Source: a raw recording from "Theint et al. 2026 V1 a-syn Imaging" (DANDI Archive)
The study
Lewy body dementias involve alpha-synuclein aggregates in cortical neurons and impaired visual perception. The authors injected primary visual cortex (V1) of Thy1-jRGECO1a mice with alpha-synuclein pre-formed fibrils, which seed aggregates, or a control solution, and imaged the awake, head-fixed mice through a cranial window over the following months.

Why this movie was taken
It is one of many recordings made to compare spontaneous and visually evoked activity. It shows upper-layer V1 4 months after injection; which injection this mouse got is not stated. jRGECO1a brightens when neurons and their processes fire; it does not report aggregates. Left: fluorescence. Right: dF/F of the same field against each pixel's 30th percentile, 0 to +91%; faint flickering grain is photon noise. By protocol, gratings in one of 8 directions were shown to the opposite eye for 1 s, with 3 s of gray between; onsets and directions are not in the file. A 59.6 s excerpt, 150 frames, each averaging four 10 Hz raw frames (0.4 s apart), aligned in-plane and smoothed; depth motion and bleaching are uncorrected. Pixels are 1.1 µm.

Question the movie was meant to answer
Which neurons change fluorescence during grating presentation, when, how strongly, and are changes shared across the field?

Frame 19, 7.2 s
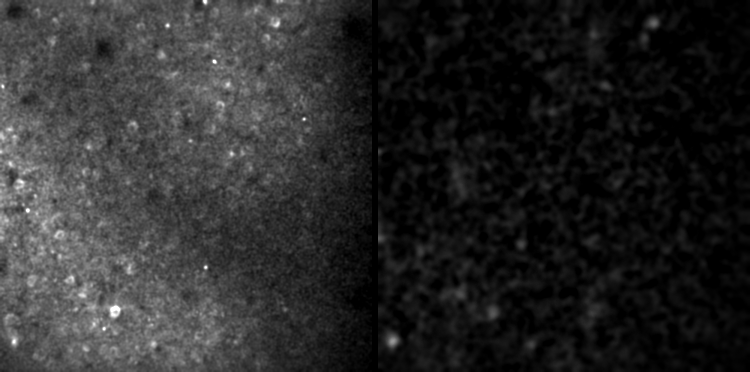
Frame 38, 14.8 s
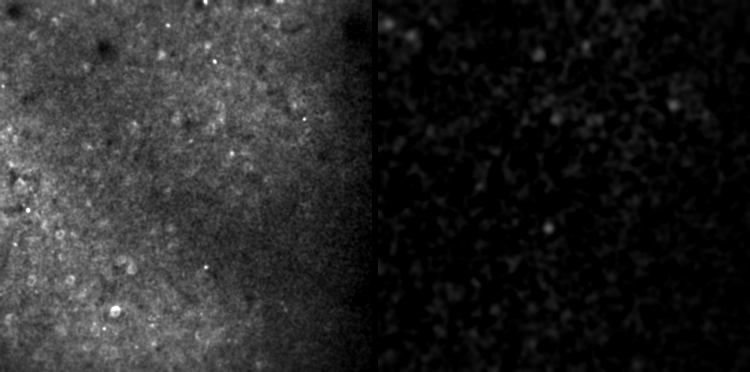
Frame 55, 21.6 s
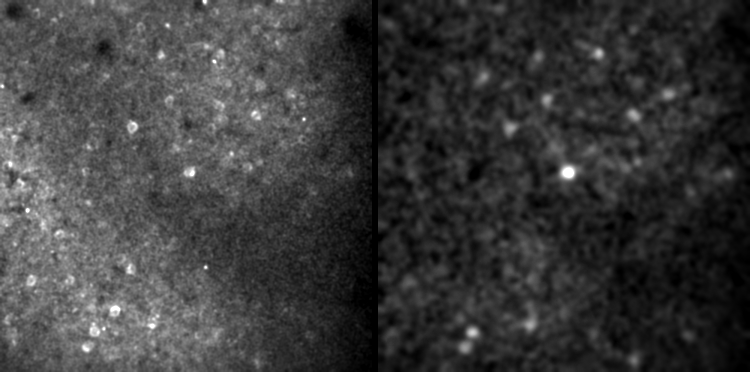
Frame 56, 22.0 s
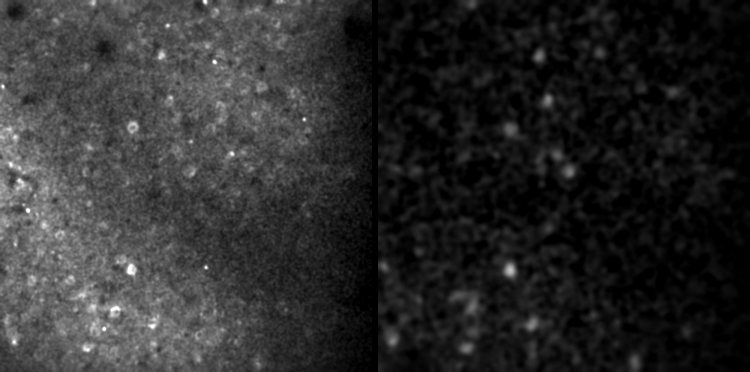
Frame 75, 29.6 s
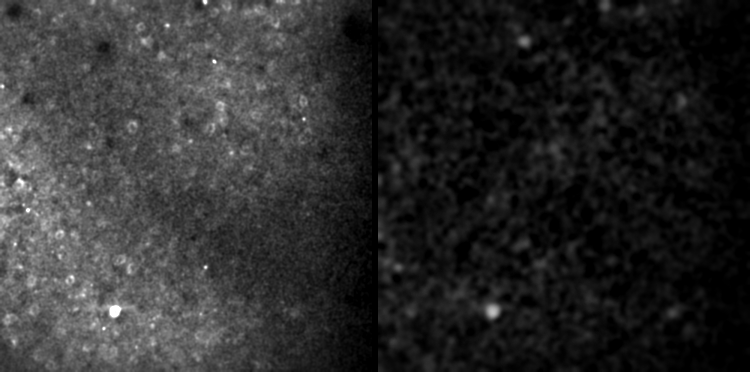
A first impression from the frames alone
The off-beat surges also cluster at one phase, about 2.0-2.8 s after the 4 s beat. The notes treat the rises at 6.4, 21.6, 30.0 and 58.0 s as departures from the grating rhythm. Measured from the preceding beat time (3.6, 19.6, 27.6, 55.6 s) they come 2.8, 2.0, 2.4 and 2.4 s later, so they share one part of the cycle and occur only in some cycles. With a 1 s grating, an offset response should follow an onset response by about 1 s, and the next onset should follow an offset by about 3 s. A delay of 2.0-2.8 s fits neither well. Inference: an intermittent late event in the gray period, such as rebound from suppression, recurrent reactivation or delayed arousal. Only four events support it, so chance clustering is possible.

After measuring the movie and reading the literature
Surges between gratings follow a lull; clustering unproven
The four extra brightenings between gratings look like real neural activity, but their shared timing is only weakly beyond what chance and a repeated lull about one second after each regular beat would give.

Two things this claim needs are unavailable: logged grating onsets and behaviour records. One it needs came out against it: averaged over 14 cycles there is no late bump above its flanks (0.006 +/- 0.012).

All four surges exist at the stated frames and delays. They look neural: 26-36 of 178 somata join each, three of four scale clearly with local brightness, and static puncta and sharpness do not jump. The 6.4 s surge scales only weakly.

Eight of 11 off-beat peaks fall 2.0-2.8 s after the beat. Whether that exceeds chance depends on the measure. Against surrogates that include the post-beat lull, the late fraction gives p=0.015-0.16 over five thresholds but the late count 0.30-0.61. The brightness-proportional component shows no late excess (p=0.14; peaks p=0.57). Soma events are slightly over-represented (289 against 248, p=0.045), and late surges share more cells with each other than with beats (p=0.042). None is corrected for multiple tests. None of three other grating movies repeats the clustering clearly.

The firmer result is a lull. Activity is lowest 1.2 s after the beat, in the component and in background-subtracted somata (p=0.003). A lull at 0.8-1.6 s appears in 3 of 4 grating movies, weakest in mouse 698, and in neither of two black-screen movies; the same mouse at 6 months lacks it in the component. Surges of similar size occur without gratings. The simplest account is that ongoing surges are held down and then resume. Rebound would predict larger surges after deeper lulls; here the correlation is about zero. An offset response is unlikely because about 1 s is near the minimum. That the lull is post-stimulus suppression is inference.

Could processing produce this? Averaging four raw frames rounds phase to 0.4 s, so delays are good to about 0.2 s. Choosing a 60 s excerpt leaves 15 cycles, and surges injected into 4 were detected only 30% of the time. Splitting signal into gain and offset can trade one for the other (correlation -0.40), but the unsplit trace is also lowest at 1.2 s. The beat is largely a near-uniform addition, as monitor light or out-of-focus fluorescence would give, so it is an imperfect clock of neural onset.

Nearest opened paper: PMC4537103, delayed V1 reactivation after brief flashes, not evident over 200 ms. The source preprint could not be read.

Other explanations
1. True intermittent late event (rebound or reactivation). For: 8 of 11 peaks, late fraction above the lull null at three of five thresholds, soma excess, shared cells. Against: no bump, count never above null, no link to lull depth, 0 of 3 repeats. Power is low: surges injected in 4 of 15 cycles detected in 30% of runs, in 8 of 15 in 63%. About 20%.
2. Arousal or movement surges with a preferred delay. For: field-wide gain shared by somata and neuropil. Untested: no behavioural record. About 12%.
3. Grating-offset response. Against: about 1 s after the beat is near the minimum; if the beat were the offset, onset would come near 3 s. About 4%.
4. Depth motion or instrument. Against: static puncta 1.05, 0.97, 0.95, 1.02 and ordinary sharpness at the four surges. About 4%. Sharpness and puncta do drop at 39-41 s.
Separate issue: the additive beat could be monitor light or out-of-focus evoked fluorescence; not separated. Some cells also rise (map).

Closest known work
PMC4537103 (opened, passages), the nearest: a brief grating flash in awake mouse V1 evokes an early response and a delayed reactivation (after 0.4 s, lasting about 2 s). Same: late V1 activity after a grating, seen with calcium imaging. Differs: not evident in LFP for flashes over 200 ms, and here the grating lasts 1 s. Left as new, if real: intermittent surges after a lull that follows a 1 s grating.
PMC5519560 (opened, passages): V1 neuropil grating responses and stimulus-independent neuropil fluctuations coherent over at least 200 um. Same: shared surges beside the response. Differs: phase in the gray interval not addressed in the passages read.
PMC12369306 (not opened, abstract): rebound after optogenetic inhibition, anaesthetised V1.
PMC10849505 (not opened, abstract): V1 activity when an expected stimulus is omitted, after training.

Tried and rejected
My first draft called the clustering not real and fully explained by the lull; a check does not support that, so it is now 'cannot tell'. Also tried: jitter nulls on somata and component; additive/multiplicative split, puncta and sharpness controls; lull-to-surge correlation (r=0.45 in 904 at 6 months by one definition, -0.05 by the other); period scan (4 s stands out in the main movie, 2.37 against at most 0.92); injected-surge power test. The soma variance test gave p=0.013 in a black-screen movie with an arbitrary beat, so its neighbouring p values are soft. Clip-wide 0.5 Hz power (11.7 x mean) falls to 3.8 in the component and a sharp beat makes a harmonic. No correction for the many tests was applied.

